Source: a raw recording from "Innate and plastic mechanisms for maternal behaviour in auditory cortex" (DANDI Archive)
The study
The authors image calcium in excitatory or inhibitory neurons of the auditory cortex of female mice while playing pure tones, recorded pup distress calls, or calls morphed to be faster or slower. They ask how much of the cortex's sensitivity to pup calls is innate, and how experience with pups and oxytocin shape it.

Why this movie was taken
It is a baseline recording from a pup-naive virgin female (C57BL/6), before co-housing with a mother and litter; the same mouse was also imaged later. Pup calls morphed in tempo (changed interval between syllables) were played, but sound times are not stored. In vivo two-photon imaging of a calcium indicator (not named) in inhibitory neurons; a cell brightens as calcium rises with firing. One grey panel, 230 frames at about 3.9 per second (0.256 s apart), 0 to 58.62 s, cut from raw frames 580-813 of 1220. Running mean of 5 frames (1.3 s), which blurs fast changes, and slight smoothing; fixed contrast, gamma 0.85, enlarged 1.5-fold. Motion and bleaching are not corrected, so shifts of the tissue may alter brightness. Fine flickering grain is photon noise. Scale not recorded; view may be rotated or mirrored.

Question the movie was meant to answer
Does calcium change in inhibitory neurons during a session of morphed pup calls, and if so in which cells, when, and together or separately?

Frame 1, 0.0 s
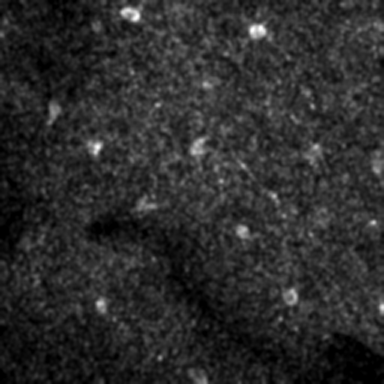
This is a sparse population of inhibitory interneurons in the auditory cortex of a living mouse that has never cared for pups. About a dozen cell bodies lie scattered through the neuropil, as expected where GABA-releasing cells are a minority, roughly 20% of neurons in mouse cortex (PMC10107844). Several are rings around a dim centre, which suggests the calcium indicator fills the cytoplasm but is kept out of the nucleus. A thin, beaded neurite runs obliquely between cells, and the diffuse signal around them probably comes from finer dendrites and axons. The dark, curving band and the separate dark patch near the edge are probably blood vessels, which hold no indicator and shadow the tissue below.

Sound reaches these cells through thalamic and local excitatory inputs. When they fire, voltage-gated channels admit calcium, and their GABA restrains neighbouring neurons, shaping how the cortex follows syllable timing. Tempo-morphed pup calls test how tightly that inhibition is tuned before maternal experience.

At this moment a few somata, notably two far from the vessel, are much brighter than the rest. They may be firing more, or simply express more indicator or sit better in focus; one frame cannot separate these, so this serves as the baseline.

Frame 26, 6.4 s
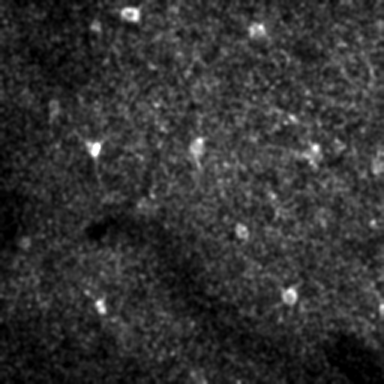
Inhibitory neurons here are active in turn: first one long neurite, then a single cell body, then the neuropil with a group of cells. By 1 s calcium rises along the oblique beaded neurite and in specks in line with its upper end, too close together to give a direction at this averaging. It peaks near 1.3 s, is still bright at 3.3 s and is back to its starting level by about 4.6 s. A burst of spikes in a parent cell outside the plane probably drove this, with the beads, perhaps dendritic swellings or axonal boutons, giving the strongest signal.

The small round cell then peaks around 4.6-5.4 s and dims. From 4.6 s the neuropil on both sides of the vessel also brightens, to about 30% above its quiet level by 5.9 s. By 6.4 s the triangular cell, the central cell, the compact cell beyond the vessel and the cell across the neurite have joined it, the first two with visible processes. Shared excitation, perhaps from sound or arousal, explains this best. A slight focus shift cannot be excluded, but the tissue barely moves sideways and most of the field brightens, with little lost in exchange.

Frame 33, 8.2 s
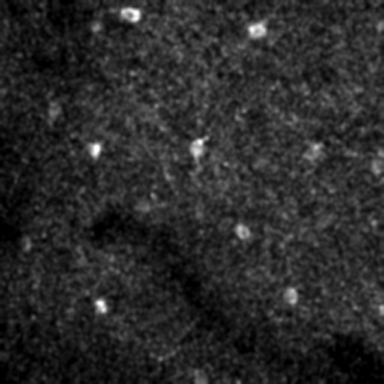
The shared rise ends first in the fine processes, while several inhibitory cell bodies are still near their peaks. The neuropil dims from about 6.7 s and is back at its quiet level by 8.2 s. The triangular cell is brightest around 6.7-7.2 s, and the central and compact cells peak near 7.2 s, about 1 s after the neuropil. By 8.2 s each has lost only part of its gain. Thin processes, with a high surface-to-volume ratio, usually clear calcium faster than somata, so this order fits cells recovering from a shared burst.

Not every cell follows. The soma across the neurite peaks near 6.7-6.9 s and then dims as its process and the nearby beads fade, and the ring below the beads falls below its earlier level at 7.7 s. The triangular cell's thin process, probably a dendrite, points toward the vessel's end and weakens as its soma begins to dim, as expected if calcium had filled both.

A small change of depth could alter which thin processes are visible. But the cells keep their places and outlines, so movement is not needed to explain this rise and fall.

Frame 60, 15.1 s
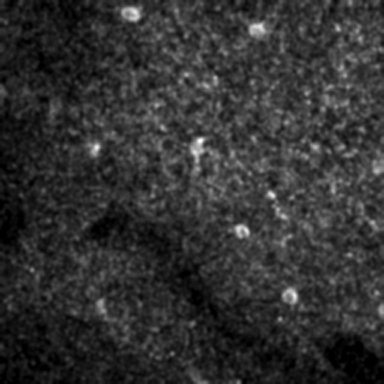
Inhibitory cells change one by one while the neuropil stays quiet, until the fine processes start to brighten together at the very end. The soma across the neurite from the central cell and the compact cell beyond the vessel both stay bright to about 10.8 s, then lose half or more of their contrast by 12.3 s. An elongated structure beyond the triangular cell also peaks near 10.8 s. The triangular cell fades slowly until about 13 s. These cells could be ending a period of shared firing, although the soma across the neurite becomes too faint to rule out a small change in depth.

The small round cell brightens by about 70% at 11.8-12.5 s in a steady outline, then drops back. The jump lasts little longer than the averaging width, so it is probably one short burst in this cell alone. The beads near it reappear by 11.8 s and stay over 3 s, longer than clearance after one brief burst, so repeated firing is likely.

From 14.8 s neuropil brightens on both sides of the vessel, to about a third above its quiet level by 15.1 s, while the somata show no gain beyond it. This begins about 10 s after the previous neuropil rise.

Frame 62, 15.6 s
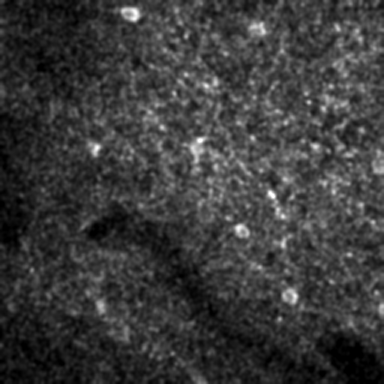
The fine processes of the inhibitory network brighten steeply over this half second, across the field, while most cell bodies gain no more than their surroundings. Neuropil signal climbs from about one third to two thirds above its quiet level. On the central cell's side of the vessel it becomes more contrasted, and a short oblique stretch of neurite sharpens between the central cell and the beads, which also brighten. Calcium entering many axons and dendrites at once could do this, since thin processes, with their high surface-to-volume ratio, often show large signals even when somata do not. Some of these processes probably belong to cells outside the plane.

Nearly all of the neuropil gains signal and the tissue does not shift sideways, so a depth change is unlikely to be the main cause: it should trade some structures for others. The triangular, central and small round cells and the ring below the beads brighten little beyond the neuropil over them. Of the two cells far from the vessel, one begins to brighten and the other dims slightly.

This is stronger than the rise that began near 4.6 s. A sound or a moment of arousal could drive both. Because the averaging outlasts this interval, the real step is probably steeper than it looks.

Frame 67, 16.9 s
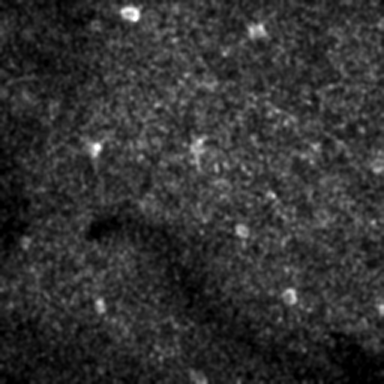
The shared rise in the fine processes peaks and then clears within about a second, as calcium would after a brief common drive. Neuropil reaches nearly 1.8 times its quiet level at 15.9 s and is down to about 1.2 times by 16.9 s. The beads fade and the short oblique neurite breaks up with it, while a different oblique neurite beyond the beads stays visible at 16.6 s. The peak comes 10 s after the weaker one near 5.9 s, so something may be driving the network at intervals, though two events cannot establish a rhythm.

The cell bodies follow selectively. One cell far from the vessel peaks near 16.4 s, about 40% above its quiet level, and the triangular cell gains about 30% by 16.9 s and shows fine processes again. The small round cell dims, the central cell loses contrast, and the ring below the beads and the compact cell barely change. At the earlier rise the triangular, central and compact cells had all joined in. The stronger neuropil response here therefore comes with a weaker somatic one, which suggests that much of it arises in processes of cells outside the plane or in dendrites without much somatic spiking.

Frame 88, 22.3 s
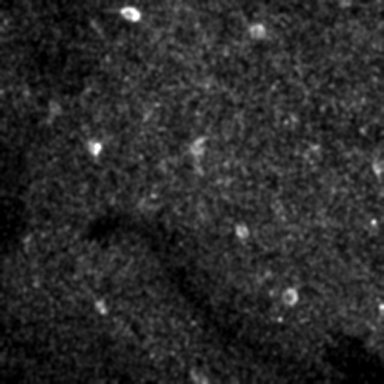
A small part of one fine process goes through a strong, local calcium rise while the neuropil is quiet and cell bodies change separately. Beside the central cell, a compact spot rises from 17.2 s, peaks near 18.2 s, stays bright to about 20.5 s and is gone by 22 s. Its surroundings hold steady and the nearby soma does not follow it, so a bouton or swelling loaded by repeated spiking is the best explanation.

The oblique beads keep different time: they are weak at 17.4 s as the spot brightens, peak near 18.9 s, decline through 21 s and break up by 21.5 s. Spot and beads therefore probably belong to different neurites. The beads' recovery while most somata keep their shape supports my first reading of that neurite as active.

The small round cell brightens by about 70% at 20.0-20.5 s in a steady outline, probably another short burst. It again follows the beads, but the delay differs from before, so no link is shown. The triangular cell rises modestly near 21.5-22 s. With the neuropil flat, these look like separate cells firing at separate times, not a common response.

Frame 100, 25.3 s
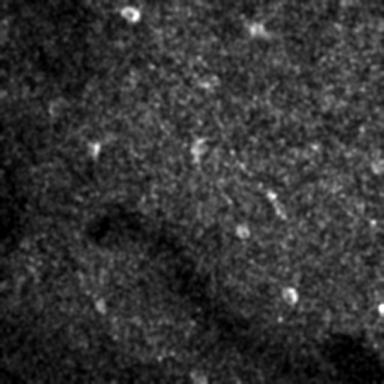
A single long neurite goes through another calcium rise here, and a broad brightening of the neuropil begins just behind it. The oblique beads near the small round cell are lost in the background until about 24.1 s, are strong by 24.6 s and peak near 25.1 s. Thin stretches and specks then trace a line from them past the central cell, the same chain that lit near 1.3 s. This supports one continuous axon or dendrite, and a burst of spikes filling it with calcium would fit, since no soma in the plane brightens with it. A depth shift would be expected to change many other structures as well.

The neuropil starts up between 24.8 and 25.1 s and is about a third above its quiet level by 25.3 s. This is the third such start, each about 10 s after the one before, which hints at a regular drive such as repeated sound, though slow swings of arousal could also recur.

The triangular cell, which was modestly bright at 24.1 s, dims by 25.3 s. The ring below the beads changes little and the small round cell shows no clear peak, so its suggested link to the beads remains unsupported.

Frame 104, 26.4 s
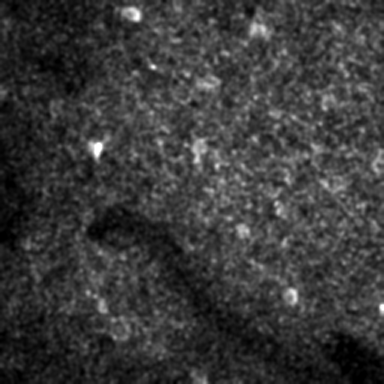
The triangular cell fires strongly, most likely, as a third shared rise spreads through the fine processes of the inhibitory network. Its soma brightens from 25.6 s in every frame and keeps its outline, gaining well over half its quiet signal by 26.4 s. The neuropil climbs to nearly 1.6 times its quiet level on both sides of the vessel and turns coarser. A straight oblique neurite emerges beyond the beads, and a faint ring-shaped soma appears past the compact cell across the vessel, probably a dim cell lit by its own calcium.

The beads do the opposite, falling back to a fragment by 26.4 s. A burst in that neurite at 24.6-25.3 s that is now clearing would do this, so its timing is separate from the shared rise. The central cell loses contrast because the neuropil around it brightens; its own signal does not fall.

A small depth change could help reveal thin structures, and the tissue does begin to shift sideways by a small fraction of a cell's width. But gains across the whole field point to calcium as the larger cause. The small round cell and the ring below the beads gain little beyond their surroundings, so the cell bodies respond selectively.

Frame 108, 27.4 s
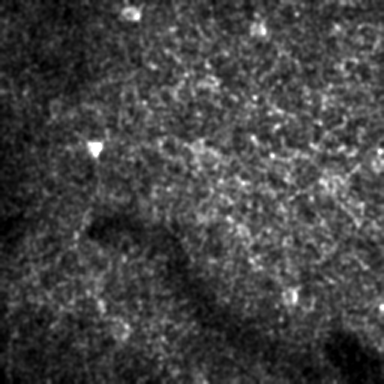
The fine processes of the inhibitory network take a second step up, from about 1.6 to 1.85 times their quiet level, so the shared drive seems to come in two waves. After a brief pause at 26.6 s the gain is clearest between 26.9 and 27.1 s. Bright puncta and threads emerge, including one crossing near the straight neurite, which itself strengthens. Gains appear on both sides of the vessel and almost nowhere is signal lost, as calcium entering many axons and dendrites would produce.

The triangular cell nears its maximum, about twice its quiet signal, and a faint process runs from it toward the vessel. A similar process showed when this cell was bright at 6.4-6.9 s, so it is probably a dendrite filling with calcium along with its soma. The faint ring past the compact cell is also brighter.

The small round cell merges into the neuropil because its background rises; its own signal holds. The central and compact cells gain nothing beyond their surroundings, although both brightened in the first shared rise. Which cells join therefore differs between episodes. The tissue is offset sideways by only a small fraction of a cell's width, so movement may reshape fine detail but does not readily explain the overall gain.

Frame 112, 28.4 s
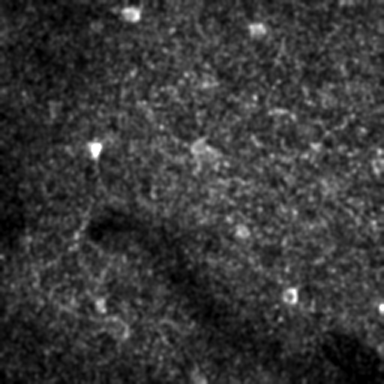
The fine processes of the inhibitory network pass their peak and begin to clear calcium, while the most active cell body holds its signal. Neuropil stays near 1.8 times its quiet level to 27.9 s, then falls to about 1.6 at 28.2 s and 1.4 at 28.4 s. This stepwise decline, after a rise that took two stages, is what shared activation would leave; one displaced raw frame would enter and leave the average in single jumps. The puncta and crossing threads fade with it.

The triangular soma remains almost as bright as at its peak. Its process, probably a dendrite, can be followed toward the vessel's end and stays visible as the surroundings dim. Calcium usually lingers longer in a soma and thick dendrite than in thin neurites, so these may still be recovering from the same drive.

As the neuropil dims, the small round cell stands out again, the ring below the beads shows its dark nucleus and the central cell regains its outline. These cells mainly regain contrast; none of them brightens strongly. The shared signal is thus chiefly in the neuropil and the triangular cell, not in all inhibitory somata.

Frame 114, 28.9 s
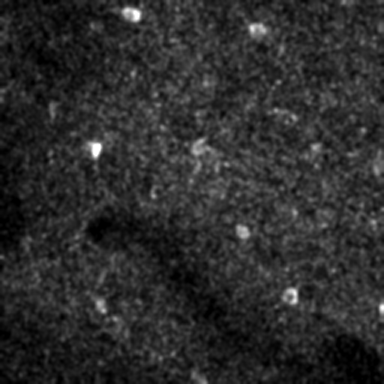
The fine processes of the inhibitory network return almost to rest while the cell bodies keep most of their signal. From 28.4 to 28.9 s the neuropil dims on both sides of the vessel in every frame, from about 1.4 times its quiet level to nearly 1.05. The oblique neurite beyond the central cell breaks up, the faint ring past the compact cell fades, and the triangular cell's process toward the vessel nearly disappears though its soma stays bright.

Calcium clearance explains this order simply, because thin processes, with a high surface-to-volume ratio, empty before somata. The fall from the plateau has taken about 1 s, partly stretched by averaging, and resembles the decline after 15.9 s. The small round cell stands out mainly because its background darkens, and the ring below the beads barely changes.

The central cell looks narrower and one cell far from the vessel dimmer at its centre, but these details are close to the photon noise. They do not show that the tissue changed depth.

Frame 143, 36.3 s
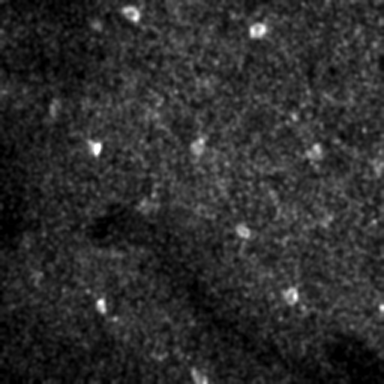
Several inhibitory cell bodies brighten together near 35 s without a matching rise in the neuropil, the clearest shared somatic change so far. Before it, the triangular cell loses its earlier gain by 30.5 s. The soma across the neurite from the central cell brightens at about 31-32.8 s, and the ring below the beads reaches its strongest signal near 32 s, about 60% above its quiet level, still as a clean ring; both then fall. The oblique beads stand out at 33-34 s while the triangular cell is at its dimmest.

By 35.1 s the triangular cell has doubled in brightness, the soma across the neurite and the compact cell have brightened too, and one cell far from the vessel peaks as a bright ring. The small round cell and the ring below the beads also rise, more modestly. Most of these stay bright to 36.3 s while the small round cell fades. The central cell does not join.

A common excitatory input or a shift of arousal could do this. However, the tissue steps sideways by about a twentieth of a cell's width at 33-34.5 s, so a small depth change may contribute, especially for the fainter cells. The beads fade as the somata brighten, so they are not driven together.

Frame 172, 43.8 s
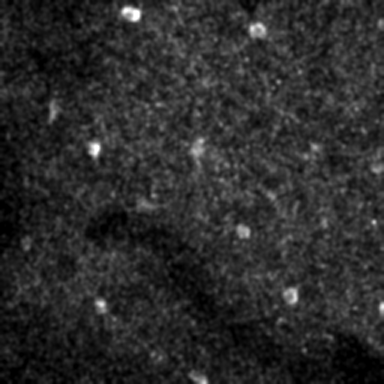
The fine processes of the inhibitory network go through a fourth, weaker shared rise, and then cells change one by one. From 36.6 s the neuropil brightens to about 25% above its quiet level at 37.6 s and is back by 38.9 s. Threads and puncta fill the central cell's side of the vessel, a straight oblique neurite appears beyond the small round cell and then goes, and the central cell brightens slightly with its lower process. This peak follows the third by about 10 s, which strengthens the idea of a regular drive, perhaps repeated sound. The compact cell dims as it happens and the small round cell loses contrast, so few somata take part.

The triangular cell instead holds a raised level from 35 s to the end of this interval, and the soma across the neurite stays bright to about 42 s before fading to faint fragments by 43.8 s. Long firing bouts could do this, although for the fainter soma a small drift out of the plane is also possible.

The compact cell brightens again near 40.7 s, a thin process beside the vessel only around 41 s, and the elongated structure beyond the triangular cell by 43.5 s. The ring below the beads stays nearly steady. These scattered changes look like individual activity.

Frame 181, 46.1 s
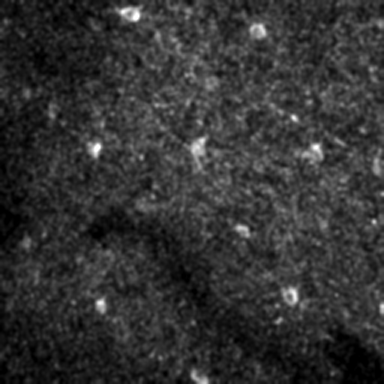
Inhibitory cell bodies and fine processes brighten together late in this interval, the fullest joint response of soma and neuropil since about 6 s. Until 45.3 s the neuropil is quiet and the triangular cell and the soma across the neurite sit low. The neuropil then rises to about 30% above its quiet level by 46.1 s. Over the same half second or so the soma across the neurite changes from faint fragments to a bright, full cell with a short process beyond it, and the triangular, central and compact somata brighten as well. Shared excitation, perhaps from sound or arousal, would do this, and the start again comes about 10 s after the last regular one.

Not all cells take part. The small round cell and the ring below the beads gain nothing beyond their surroundings, and one of the two cells far from the vessel dims slightly. Different inhibitory types could receive different inputs, but nothing here identifies the types.

On the farther oblique neurite, a spot brightens steadily from 44.5 s, before the neuropil, so it may be a bouton with its own calcium rise. The oblique beads near the small round cell fade meanwhile. A slight focus change could add to the return of the faintest soma.

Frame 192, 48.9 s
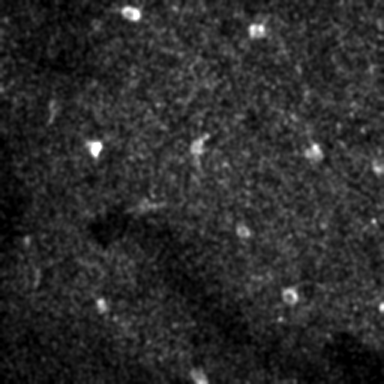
The fifth shared rise peaks and clears, again faster in fine processes than in cell bodies. Neuropil reaches about 1.5 times its quiet level at 46.8-47.1 s, then falls to rest by 48.9 s. The spot on the farther neurite peaks at about the same time and fades over the next second or so, which fits local calcium being cleared. The soma across the neurite peaks near 46.8 s and stays bright, while the central cell declines only slowly.

The triangular cell lags: it keeps brightening until about 48.4 s, to twice its quiet level, more than 1 s after the neuropil peak, and is still bright at 48.9 s with its surroundings dark. Slow somatic clearance alone would not make it rise, so it probably keeps firing after the shared drive has ended. Its dim interior fills in as it brightens, which bright cytoplasm above and below the nucleus could produce without any movement.

The small round cell and the ring below the beads gain nothing beyond their surroundings and one cell far from the vessel dips, so the response remains selective. Thin structures beside the vessel and beyond the triangular cell stand out as the neuropil darkens, partly by contrast; a slight depth change could help.

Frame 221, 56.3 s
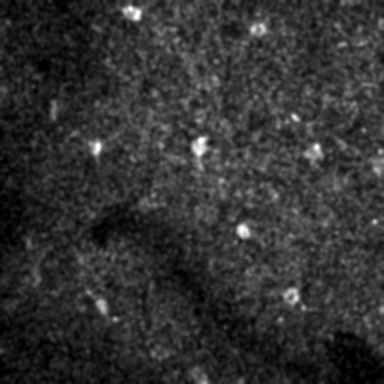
The inhibitory network stays fairly quiet until about 55 s, with single cells active in turn, and then a new shared rise begins. One cell far from the vessel brightens by about 70% near 51.2 s and falls again, and the soma across the neurite peaks near 52.2 s. The triangular cell dims by 51.5 s, partly recovers at 52.7 s and then sinks to one of its lowest levels by 56 s. A soma at the tissue edge is bright from about 52 to 55 s and then fades. A compact spot on the farther neurite shows at 52.7 s and again by 56.3 s, perhaps a bouton firing twice.

At 55.3 s the small round cell starts to brighten, before the neuropil, and is nearly double its quiet level by 56.1 s. The central cell and the soma across the neurite follow, and the neuropil, which starts up near 55.8 s, is 30% above rest by 56.3 s. The start is about 10 s after the previous one, so a repeating sound or recurring arousal is plausible.

The tissue sits a small fraction of a cell's width to one side from about 54.8 s, so a depth change may contribute. The ring below the beads stays steady and the triangular cell is dim, so even now only some cells take part.

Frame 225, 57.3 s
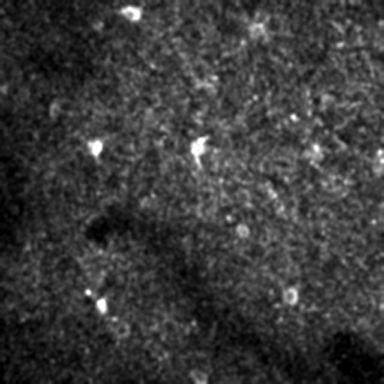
The sixth shared rise develops, and inhibitory cells join it in turn, not all at once. Neuropil climbs from about 1.3 to nearly 1.6 times its quiet level by 57.3 s. The central cell reaches more than twice its quiet signal near 57.1 s, its strongest in the movie, in a familiar outline with its lower process bright. The triangular cell, dim a second earlier, doubles. The compact cell also doubles, and a spot on a short process beside it lights with it, as a dendrite or axon filling with its soma would. The faint ring-shaped soma past the compact cell reappears, as it did in the strong rise at 26.4 s.

The small round cell goes the other way: it peaked about a second before the neuropil and now fades to near rest, so it fires early or independently. The ring below the beads and one of the two far cells gain nothing beyond their surroundings.

A beaded oblique neurite and finer threads emerge as well. Some may be helped by the tissue moving back sideways by a small fraction of a cell's width, but brightening across the whole neuropil and in three separate somata supports a shared calcium rise, perhaps driven by sound or arousal.

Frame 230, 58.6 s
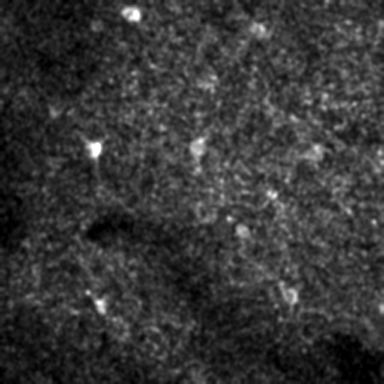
The recording ends during the sixth shared rise, with cells already leaving it at different times. Neuropil holds at about 1.55 times its quiet level to 58.4 s and only begins to dim at 58.6 s. The central cell falls step by step from 57.3 s and its lower process breaks into faint specks, as calcium cleared after a burst would produce. The compact cell starts to fade by 58.6 s, and the spot beside it weakens too.

The triangular cell keeps brightening and shows fine processes again, one reaching toward the vessel. It also stayed bright longer than the neuropil after the peaks near 27.4 and 47.1 s, so late or prolonged firing seems characteristic of this cell. A pair of beads on the oblique neurite brightens by 57.6 s and weakens by the end, probably another calcium rise in that process. The small round cell is back at rest and the ring below the beads gains nothing beyond its surroundings.

Over the whole minute, six neuropil rises came about 10 s apart, each with a different subset of somata. That spacing suggests repeated sound, but without sound times it could also reflect arousal, and small movements prevent certainty about the finest structures.

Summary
Inhibitory interneurons of the auditory cortex receive thalamic and local excitation; when they fire, calcium enters and their GABA restrains neighbours, shaping how the cortex follows syllable timing. Here about a dozen somata, many with dark centres where the indicator is probably kept out of the nucleus, lie among fine neurites near vessels. The main event is a repeated rise of the neuropil on both sides of the vessel, peaking at 5.9, 15.9, 27.4, 37.6, 47.1 and 57.3 s, at about 25 to 85% above its quiet level and lasting 2 to 4 s. Some somata join: the triangular, central and compact cells and the one across the neurite at 6-7, 46-48 and 57 s, but mainly the triangular cell at 27 s. Other activity falls between these: a spot beside the central cell at 17.2-21.5 s, bursts in the small round cell near 5, 12, 20 and 56 s, the ring below the beads at 32 s, and a group of somata near 35 s. A long beaded neurite brightened at 1.3, 15.9, 18.9, 25.1, 33.5 and 57.9 s.

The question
Yes, calcium very probably changes in inhibitory neurons, both together and separately. The shared part is mostly in fine processes, with a different subset of somata each time; the triangular cell is more than twice as bright at 27.4 and 58.6 s as at 33.5 s, while the small round cell keeps its own times. Movement is a lesser cause: the tissue shifts sideways by no more than about a twentieth of a cell's width, somata keep their shapes across the minute, and nearly all neuropil gains signal in the strong rises. Small depth changes may still affect faint somata and thin neurites; in other work boutons change brightness strongly, but somata little, with shifts of a few microns (PMC7318612). The spacing of about 10 s is too regular to be likely by chance, and a later recording of this mouse during the same kind of calls shows neuropil peaks near 20, 30, 40 and 50 s. The calls are therefore a plausible driver. Without sound times this is not proven; arousal could recur too, and no tuning to tempo can be read.

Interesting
First, the neuropil rises are regular but recruit different somata. The cells may be tuned to different call tempos, if each rise followed a different call, or may respond variably. Confidence in the rhythm is high, in its cause moderate. Aligning many trials to recorded sound times, with pupil and running measured, would decide; in auditory cortex arousal changes somatostatin-cell activity only subtly (PMC10216262).

Second, the beaded neurite brightens along one long line, largely without the somata in the plane, and the spot near the central cell keeps different time. They are probably processes of two different cells, with local calcium at boutons or swellings. Confidence is moderate; fast volumetric imaging with a calcium-insensitive second fluorophore would test it.

Third, the triangular cell outlasts the neuropil at 28.9 and 48.9 s, and its process, probably a dendrite, runs toward the vessel's end. Interneurons that make nitric oxide control arterial diameter in mouse cortex (PMC7556878), so contact is conceivable, but it is only a guess from one plane. A structural stack with vessel dye and imaging of vessel diameter with this cell's calcium would test it.

